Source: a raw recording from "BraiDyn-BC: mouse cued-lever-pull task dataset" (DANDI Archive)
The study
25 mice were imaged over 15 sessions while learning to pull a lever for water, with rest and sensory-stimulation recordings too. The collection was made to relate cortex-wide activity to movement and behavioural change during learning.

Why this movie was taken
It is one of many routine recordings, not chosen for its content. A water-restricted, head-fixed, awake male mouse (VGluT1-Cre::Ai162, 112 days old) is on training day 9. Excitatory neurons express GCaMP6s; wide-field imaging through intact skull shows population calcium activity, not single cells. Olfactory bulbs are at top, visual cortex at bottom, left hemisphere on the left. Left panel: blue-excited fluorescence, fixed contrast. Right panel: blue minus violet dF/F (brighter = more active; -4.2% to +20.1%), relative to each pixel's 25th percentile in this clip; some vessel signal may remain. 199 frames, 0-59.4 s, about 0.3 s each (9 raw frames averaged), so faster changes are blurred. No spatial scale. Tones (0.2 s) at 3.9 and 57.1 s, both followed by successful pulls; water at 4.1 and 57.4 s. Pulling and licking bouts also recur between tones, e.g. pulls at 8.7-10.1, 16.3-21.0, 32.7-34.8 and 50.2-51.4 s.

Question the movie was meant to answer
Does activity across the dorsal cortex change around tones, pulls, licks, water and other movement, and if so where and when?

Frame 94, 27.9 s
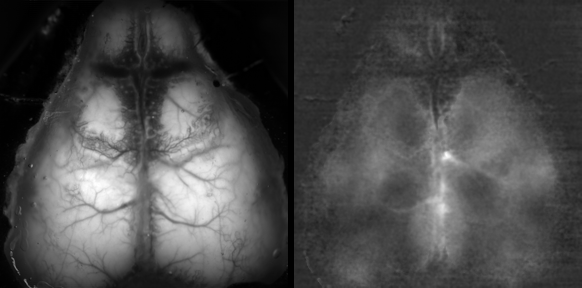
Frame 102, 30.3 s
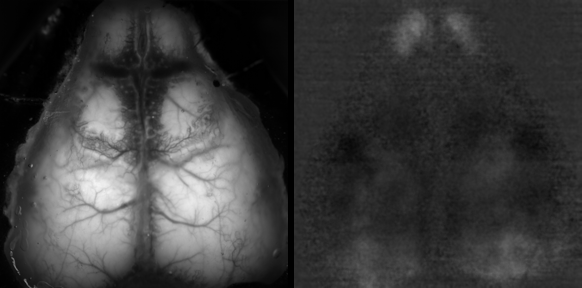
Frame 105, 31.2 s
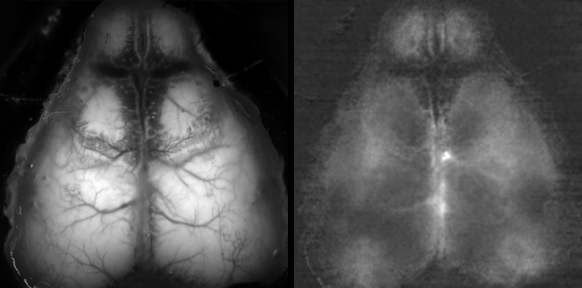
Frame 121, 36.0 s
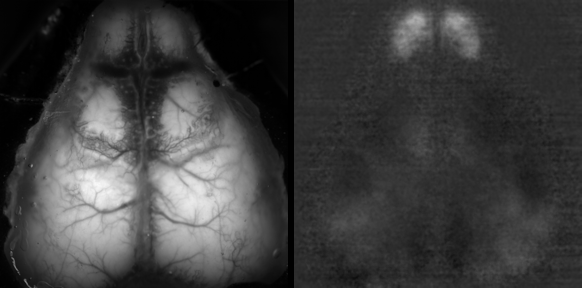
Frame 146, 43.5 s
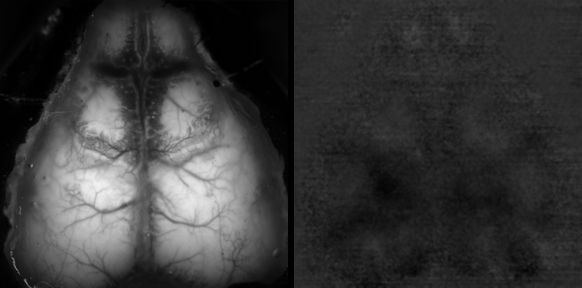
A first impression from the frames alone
A lateral patch and a small same-side frontal focus light up together between bouts, left-only, bilateral, then right-only. Frames: faint paired frontal foci accompany the lateral patches at 27.0 s. At 42.3 s a left lateral and a left frontal focus stand alone; at 44.1 s both pairs appear; at 46.5 s a right frontal focus and a right lateral spot appear over suppressed visual cortex, with parietal remnants. The notes treat these as separate leftovers, but the sites roughly repeat and the side changes together. Established: barrel cortex and whisker motor cortex are strongly linked on the same side. Inference: this may be a whisker sensorimotor loop running between pulls, with one side active when one whisker pad moves or touches something. The frontal foci overlap the medial frontal areas that are dark gaps during bouts (16.8, 57.6 s), so the frontal node may be in push-pull with licking and pulling. The 36.0 s frame has medial frontal signal without a clear lateral partner, so the pairing is not absolute.

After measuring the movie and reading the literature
Whisker touch and motor areas brighten together, one-sided
In three one-minute movies of one mouse, a patch in the probable whisker-touch area and a small frontal patch rose and fall together more on the same side than across sides, during the task and at rest, as expected from a known brain map; why one side is sometimes brighter was not tested.

Untested first: these clips contain no whisker or face measure, so whether one whisker pad drives the one-sided events is unknown. No atlas or stimulation map was opened, so 'whisker cortex' is inferred from position. No violet or GFP movie was available, and my surrogate control for the ordered map failed.

What is seen: 4 of 4 named events show compact foci, at frames 91-92 (both sides), 140-142 (left), 147-148 (both) and 155-156 (right). The left event is large, 6.8% against 0.2%. The right event is small and mainly relative to dark surroundings.

The pairing is more than coincidence. Left-minus-right lateral and frontal signals correlate at 0.73-0.75, largest shifted-time value 0.28, and at 0.72-0.74 without the four events. Other sites follow too (0.27-0.62), so much of this is whole-hemisphere imbalance; with that removed, 0.54 remains. Same side beats opposite side in 6 of 6 side-by-movie comparisons in this mouse, though narrowly in one (0.48 against 0.36). Two of two rest movies repeat it. Three of three other mice have a medial frontal peak, but picked by maximum and without a null.

Could processing make it? Averaging nine frames hides lags below 0.3 s but cannot pair distant sites. A fixed baseline only shifts levels, and one-pixel smoothing is far too local. Mirroring forces symmetric maps, so I also tested hemispheres separately. Blood-flow correction enlarges the left event by 1-2% and flips the sign at frame 148, but blue alone gives r 0.79. Motion is at most 0.05 px. A one-minute excerpt limits how general this is.

Two parts of the reading fail. Coupling is 0.85 in bouts and 0.72 between; 9 of 18 asymmetry peaks fall in bouts. The frontal sites are brighter, not darker, in bouts.

Moving the lateral seed moves the frontal partner in order in 12 of 12 hemispheres (6 movies, 4 mice): more lateral with more anterior, more posterior with more medial. Seeds overlap and some peaks touch the zone edge, so I claim agreement with published anatomy, not significance.

That anatomy is known: the nearest opened paper, PMC11469677, shows the mirror map by tracing and optogenetics, and PMC4909937 shows same-side motor islands for barrel seeds. The source paper does not report the pairing in the passages read. The best account is ordinary same-side sensory-motor coupling, visible when global signal is low or one side dominates. Gross movement does not track the asymmetry.

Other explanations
1) One-sided whisker movement or touch triggers the events (first reader's loop). Untested; not exclusive of the best explanation; about 0.4 that it triggers most. Load sensor did not track asymmetry (rho 0.03, p 0.88, 30 two-second bins) although it tracked global signal (rho 0.86), but it is not a whisker measure.
2) Coincidence of unrelated leftovers. Against: shifted-time null and r 0.72-0.74 without the four events, repeat in 2 of 2 movies. <0.02.
3) Blood flow or its correction. Against: present in blue alone. For: implied violet asymmetries correlate 0.36, and frame 148 changes sign. Violet not seen. About 0.05 for the main effect.
4) Image movement. <=0.05 px, uncorrelated. <0.01.
5) Whole-hemisphere imbalance. Real contributor (other sites r 0.27-0.62); pair survives removal at lower r, 0.54. About 0.08 as full account.
6) Bout-specific push-pull of the frontal site. Came out against. About 0.03.

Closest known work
NEAREST: PMC11469677 (opened by passages): axon tracing plus optogenetics with wide-field imaging in awake mice; more lateral somatosensory sites map to more anterior motor cortex, mirror-reflected. Same: topographic pairing with the same order. Differs: evoked, no left-right asymmetry of ongoing activity.
PMC4909937 (opened by passages): barrel-cortex seeds in head-fixed GCaMP6 mice give 'expected' same-side motor islands during spontaneous activity and water reward. Same: nearly the same correlation result. Differs: no one-sided events in the passages read.
PMC5328594 (opened by passages): barrel neuron spiking linked to barrel and motor cortex of both hemispheres; cites Ferezou 2007, Mohajerani 2013, Vanni & Murphy 2014 as consensus. Differs: bilateral, spike-triggered.
PMC5196025, PMC5798595 (opened by passages): wS1 strongly innervates wM1; stimulation moves whiskers.
PMC3556600 (opened by passages): rat tracing; S1 whisker inputs to a motor strip, parietal inputs more medial; fits posterior seeds having more medial partners.
PMC10731520 (opened by passages): whisking-related wide-field signals; no one-sided pair found.
PMC8788860 (opened by passages): layer 2/3 wS1 neurons project to wM1 and wS2; anatomical support only.
PMC6608481 (Vanni & Murphy 2014): not in the open collection.
LEFT AS NEW: only that the pairing shows in left-minus-right ongoing signal in these clips; a method variant.

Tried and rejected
Between-bout specificity: equal asymmetry, coupling in bouts at least as high. Push-pull: frontal sites higher in bouts. Load-sensor link: none for asymmetry, while the same test finds the global signal. Frontal lagging lateral: peak at lag 0; +1 and -1 frame 0.53 vs 0.49, not resolved. Partial correlations: same side 0.66-0.81, cross -0.54 to -0.69; negative cross values are expected from global-signal removal and were not interpreted. Smooth-noise surrogate: undefined, inconclusive. Within-hemisphere mirrored-map trends not supporting a simple second axis: seed x with frontal x -0.47 to 0.12, seed y with frontal y -0.15 to 0.12.

